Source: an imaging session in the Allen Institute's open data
# Three licking cells in motor cortex grew more responsive during a brain–computer task that paid for noise

One neuron in this mouse's motor cortex was put in charge of its water supply, and 156 of 157 trials ended in a drink. That looks like mastery. But the neuron's optical signal was so noisy that random flicker would have earned the same rewards at nearly the same speed. The session became, in effect, half an hour of watching the cortex while water arrived almost whatever it did.

The cortex did not stay still. In the average bout of licking, four cells lit up in three stages. The cell that controlled the water came first and ended the session no more active than it began. The other three, which controlled nothing, doubled or tripled their responses while the number of licks in a bout stayed the same.

## The circuit and the task

Layer 2/3 of motor cortex combines sensory and premotor input and passes it to the deeper neurons that command movement. A brain–computer interface tests how flexible this layer is by tying reward to one chosen cell, the conditioned neuron. In published work on this task, mice raised that cell's activity within tens of trials, mostly in the last second before reward, while most surrounding cells changed little (Daie and colleagues, 2026, preprint).

Here a two-photon microscope followed 24 hand-picked cells, 120 micrometres deep in the primary motor cortex of a six-month-old female, at 58 frames per second. Three minutes of rest preceded 29 minutes of task. The mouse carried the gene-editing enzyme Cas9, but the records name no edit, fluorescent indicator, cell type or training history. I treat brightness as a calcium signal, a slow proxy for firing.

On each trial a spout started 7 mm from its drinking position. Whenever the conditioned neuron was brighter than a threshold, the spout advanced, with a delay of about 40 ms. If it arrived within 10 seconds, a lick released water. The spout then stayed for at least three seconds, and withdrew for the next trial once the neuron had been dim for 0.2 seconds. After trial 14 the gain was halved, so that the same brightness moved the spout half as fast. Unless stated otherwise, the task numbers below come from the 143 trials after that change, and ± gives the standard error.

## Noise brought the spout in

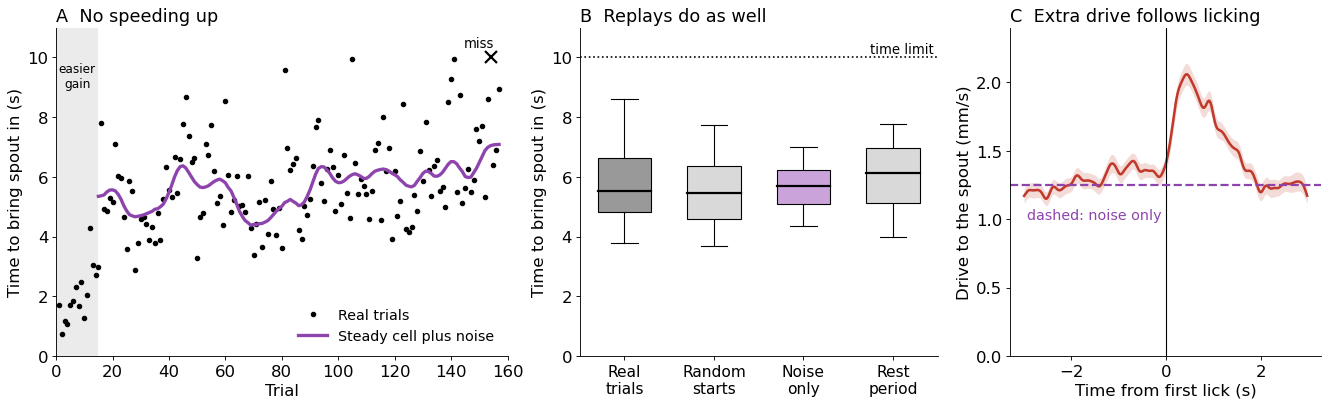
The conditioned neuron's threshold sat less than 4% above its resting brightness, while its signal jumped at random by about 17% from frame to frame. That flicker made up 94% of the signal's variance. It was far too fast for calcium and was probably photon noise. Some 42% of frames crossed the threshold. Upward jumps moved the spout and downward jumps cost nothing, so the spout crept forward like a ratchet.

Real trials took a median of 5.5 seconds. The neuron's trace, replayed through the same rule from random moments, also took 5.5 seconds. Its trace from the rest period, before any trial had run, took 6.1 seconds and always beat the time limit. A simulated cell with the same slowly drifting average brightness and the same noise, but no bursts at all, took 5.7 seconds and supplied 97% of the real drive. That average includes the neuron's real activity, but even at the dimmer level between lick bouts, noise supplied 89% and won every trial. Had the real signal been averaged over a quarter of a second before meeting the threshold, only 9% of trials would have succeeded.

Performance worsened a little, from 5.3 seconds in the first 40 of these trials to 6.2 in the last 40. The neuron dimmed by 2% over that span, and the simulated cell slowed by the same amount. The high success rate is therefore no evidence of learned control. A likely consequence is that the circuit had little to learn from, since success hardly depended on what it did.

## The conditioned neuron joined in when licking began

The conditioned neuron did carry a real signal, but it came late. The cell did not brighten at the cue that started a trial, and neither did any of the other 23. While the spout approached, it stayed 0.6% below its own average.

Then the mouse began to lick. On all 142 rewarded trials the tongue touched the spout before it had finished travelling, typically with 1.4 mm to go and 0.9 seconds before water. The neuron reached half of its response 0.12 seconds after that first contact and peaked at 6% after 0.4 seconds. The spout sped up from an average of 1.1 to 1.6 mm per second, which saved about 0.4 seconds per trial (panel C above shows the underlying drive).

This closed a small loop through the outside world. Noise brought the spout within reach, the mouse licked, the neuron brightened, and the spout came in faster. Seen from the moment of reward, the neuron ramps up in the final second, as a trained cell should. Yet it also brightened by 3.0 ± 0.9% in 41 dry bouts of licking between trials, when no new water came and it could not advance the spout.

The simplest reading is that the cell belongs to a circuit for mouth and face movements, and that its help with the task was a side effect. Calcium is too slow to show whether it helps command the first lick or reports the touch, and licks that fell short of the spout went unrecorded.

## Four cells divide a lick bout between them

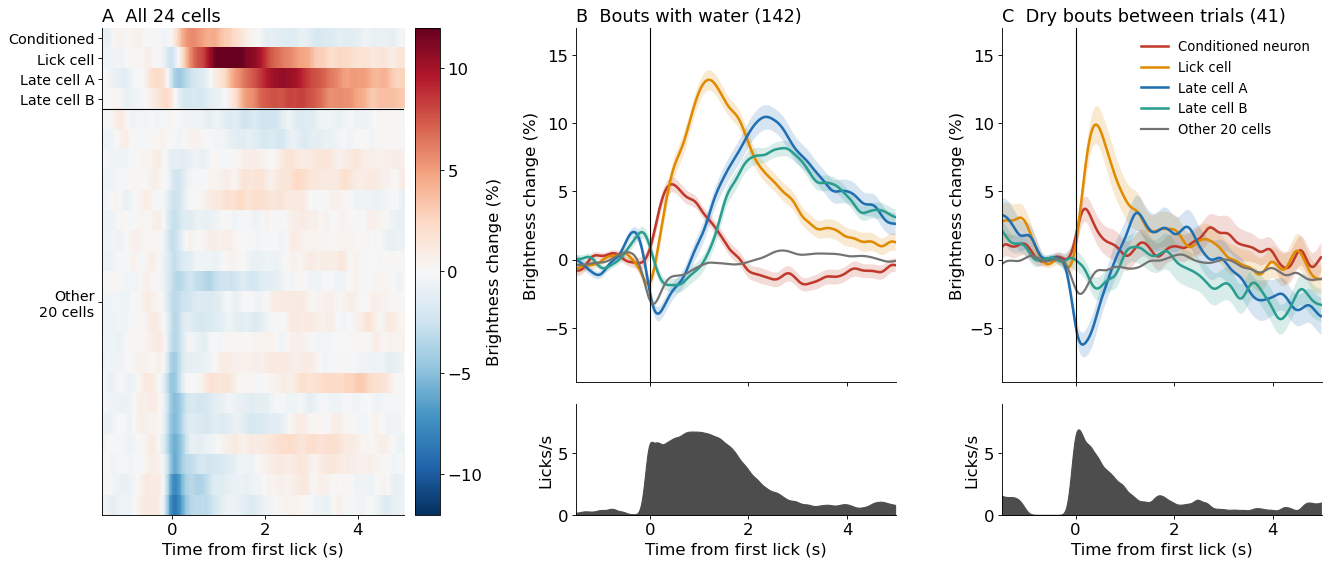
A rewarded bout lasted about 2.1 seconds and held 14 licks. Three other cells took over from the conditioned neuron as it unfolded.

The first, which I call the lick cell, gave the largest response. It peaked at 13%, 1.2 seconds after the first lick, and stayed bright for as long as the tongue kept working. When bouts lasted 1.0 second longer, its signal fell 0.9 seconds later. The conditioned neuron's signal stretched by about as much, so that cell does not simply mark the start of a bout. But it faded about a second sooner, losing half its response by 1.25 seconds, shortly after water came and with licking still in full swing.

Two late cells, A and B, reached half height almost together, at 1.4 and 1.5 seconds. They peaked at 11% and 8%, at about 2.4 and 2.8 seconds, just after the tongue had stopped. Their early rise did not predict how soon licking would end, which argues against their being a stop command. Cell A's rise shifted little with the length of the bout or the arrival of water, so it looks like a delayed response to licking itself. Cell B peaked about 0.8 seconds later in long bouts than in short ones, and might follow swallowing or the return of the jaw. That is a guess, because only tongue contacts were measured.

The sequence was clear only in these four. With fluctuations shared across the field set aside, their average time courses predicted 16 to 34% of the variance in held-out trials. No other cell exceeded 3%, although ten did slightly better than chance. Four in 24 is not an estimate for the cortex as a whole: the cells were hand-picked, and the responders were all among the eight brightest, where activity is easiest to see.

Licking activity in motor cortex is well known. Neurons in its tongue and jaw region encode lick direction (Mayrhofer and colleagues, 2019). Elsewhere in the motor system, cerebellar Purkinje cells ramp before bouts start and end (Gaffield and colleagues, 2022). The staggered responses here could reflect different inputs arriving at different phases of the bout. Their order does not show that one cell drives the next.

## The early cells follow the tongue more than the water

The lick cell did not need water. In the first second of a dry bout it rose by 8.4 ± 1.3%, against 6.7 ± 0.7% in the first second of a rewarded bout, most of which also passed before the water came. Its larger eventual peak with water fits with those bouts lasting longer, 2.1 seconds against 0.8.

Across the task, lick timing predicted 23% of the lick cell's moment-to-moment variance in held-out data, and 6 to 11% in the other three cells. Knowing when water came added about 0.2 percentage points at most, although licking itself largely gave that moment away.

The case is weaker for the late cells. After dry bouts, cell A rose by only 3.2 ± 1.2% and cell B by an uncertain 1.8 ± 1.1%, compared with about 8% after rewarded bouts. Water alone predicted cell B almost as well as licks did, 9% against 10%. Long bouts and water nearly always came together, so these cells could be responding to either. Nothing here requires a separate reward signal, but one cannot be excluded for the late pair.

## The responses that grew belonged to cells with no control

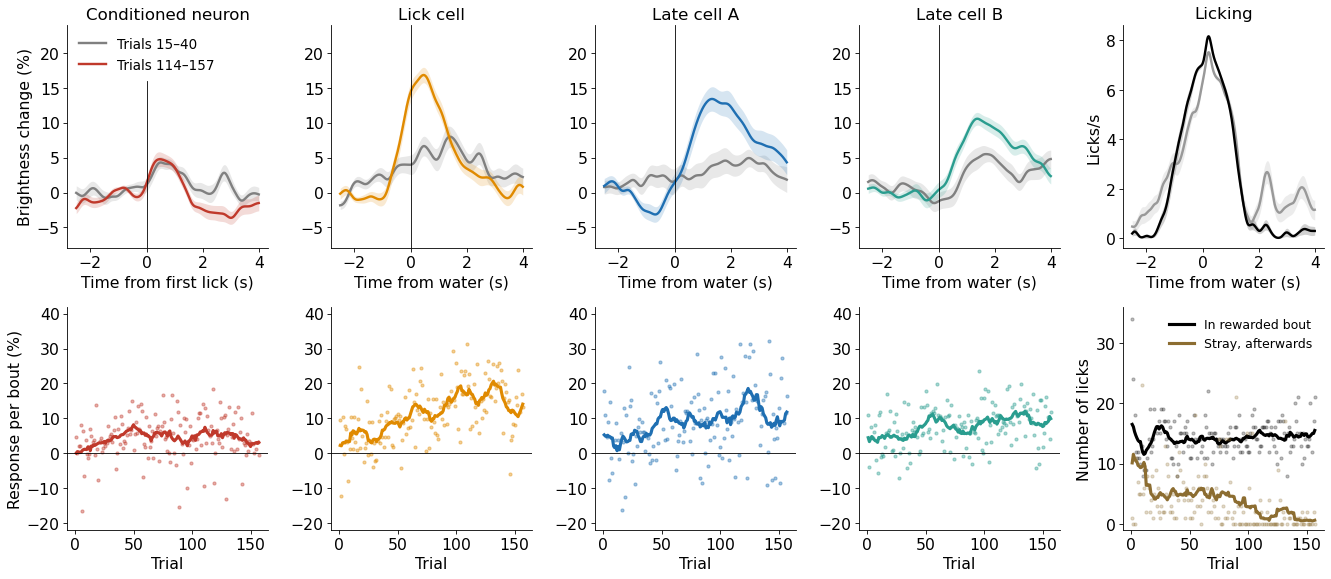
Between trials 15–40 and trials 114–157, the lick cell's response, measured around its peak, rose from 5.2 ± 1.3% to 15.4 ± 1.1%. Late cell A went from 4.1 ± 1.7% to 12.7 ± 1.7%, and late cell B from 5.0 ± 1.2% to 9.8 ± 0.8%. The late cells made most of their gain by about trial 50, some eight minutes into the task. The lick cell went on climbing until about trial 100.

The conditioned neuron went from 3.8 ± 0.9% to 4.5 ± 0.9%, which is no detectable change. One observation cuts the other way. Its response did climb over the first 60 trials, from about 1% to 6%, which is when learning usually occurs. But this happened because the cell started the task unusually bright between bouts and then settled. The level it reached during licking was 8.6% above rest in the first 14 trials and 4.9% at the end. Its activity became more confined to licking without becoming greater.

More licking does not explain the growth in the other three. Rewarded bouts held 14.7 licks early and 14.8 late, although they tightened from 2.5 to 2.1 seconds and the rhythm quickened from 6.7 to 7.1 licks per second. A better view of the cells is also unlikely to be the main cause. The field as a whole brightened by 8%, far short of a threefold change, and the three cells' fluctuations away from licking did not grow appreciably.

The image did move. It took small sideways steps near trials 24 and 61, the second close to one of the lick cell's rises, though that cell also grew before and after it. The estimated focus strayed by more than 5 micrometres for 29% of the time in late trials, against 7% in early ones. The lick cell's growth survived allowance for lick number, rhythm and tissue movement together. That of the late cells kept its size but became less certain, at 9 ± 4 percentage points for cell A and 6 ± 2 for cell B.

Behaviour changed in other ways too. Stray licks after the rewarded bout fell from 9.6 per trial in the first 14 trials to 4.5 in trials 15–40 and 1.3 at the end. The tongue came to make first contact at 1.25 mm instead of 2.0 mm, so the mouse either waited longer or reached less far. The jolt that the first lick gave to the image more than doubled, which hints at a change in force or posture.

So the cells' responses grew as drinking became a single, compact act. One possible mechanism is that reward strengthens the inputs to whichever cells are active around it, whether or not they caused it. That would leave unexplained why the conditioned neuron, also active near reward, gained so little. Alternatively, falling thirst or an altered tongue movement changed the input to these cells without any local plasticity. One session cannot separate these accounts.

## The late pair is already correlated at rest

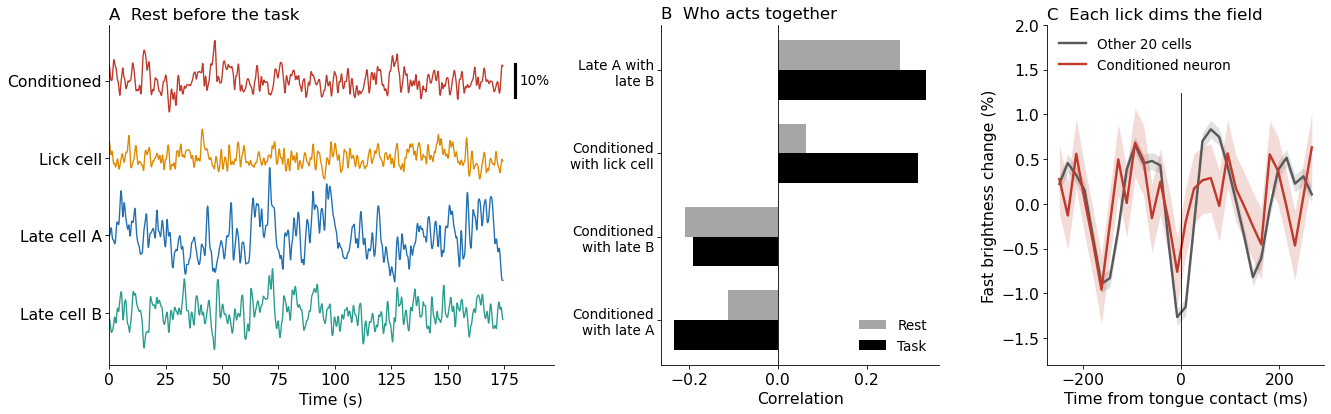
The two halves of the sequence behaved differently before the task. The lick cell was comparatively quiet, with slow fluctuations of 2.0% at rest against 5.1% in the task. The late cells were about as active at rest as in the task: 6.2% against 6.0% for cell A, and 3.8% against 4.3% for cell B.

They also rose and fell together. With field-wide fluctuations set aside, their correlation was 0.28 at rest and 0.33 in the task, where chance at rest stayed within about ±0.14. This was among the strongest of the 276 pairs at rest, although nine others reached 0.2, so leftover movement may contribute. The two shared almost none of their frame-to-frame noise, so they are not one cell counted twice. The conditioned neuron moved against both in the task (about −0.2), as their different timing would suggest. At rest it clearly opposed only cell B (−0.21), and only in the first half of the three minutes.

The conditioned neuron and the lick cell showed a different pattern. They were unrelated at rest (0.06) and correlated in the task (0.32), largely because licking recruited both.

The late pair may share an input that is active without the task, so that drinking came to set the timing of activity that was already there. That input could simply report small mouth or body movements, which were not recorded at rest.

## Most apparent suppression is the brain moving

At the first lick, 20 of the 24 cells dimmed, and the field as a whole lost about 5% of its brightness. This resembles a wave of inhibition, but it is too quick. Each later lick produced its own dip of about 2% from crest to trough, centred on tongue contact and gone within roughly 70 ms (panel C above). Somatic calcium signals do not normally fall and recover that fast. The tongue and jaw were almost certainly shifting the tissue under the microscope.

Movement probably also accounts for the largest patterns that the cells shared. A common dimming made up 29% of their variance on a half-second scale. A second pattern, in which some cells brightened as others dimmed, made up 17% and followed the microscope's once-a-second estimate of focal depth. The common dimming had nearly the same form at rest, so its recurrence is no evidence of a neural ensemble.

The four-cell sequence does not look like this artefact. It kept its order and most of its size in the 52 bouts when the estimated focus stayed within 3 micrometres. In 38 comparable jolts of the field without licking, none of the four cells brightened. The other 20 cells, which stand in for background fluorescence, showed no comparable rise.

True suppression may be present, but it is small. The late cells kept a dip of about 1.4% early in the bout after allowance for movement, and two otherwise quiet cells dimmed by 1.6% one to two seconds after water. Leftover movement or changes in blood volume could produce effects of that size.

## What this session shows

In this one mouse, a few superficial motor cortex cells were active early in a lick bout, throughout it or around its end, and the responses of three of them roughly doubled or tripled within half an hour. In the published task, where reward depends on the conditioned neuron's bursts, that neuron typically outgrows most of its neighbours. Here that dependence was nearly absent, and so was the selective growth. This fits the idea that a cell is singled out only when its activity makes a difference to the outcome, but it is weak evidence for it. Even in the published work the conditioned neuron ranked among the lowest 15% of cells for growth about a quarter of the time, and this mouse differs from those animals in genotype and possibly in much else.

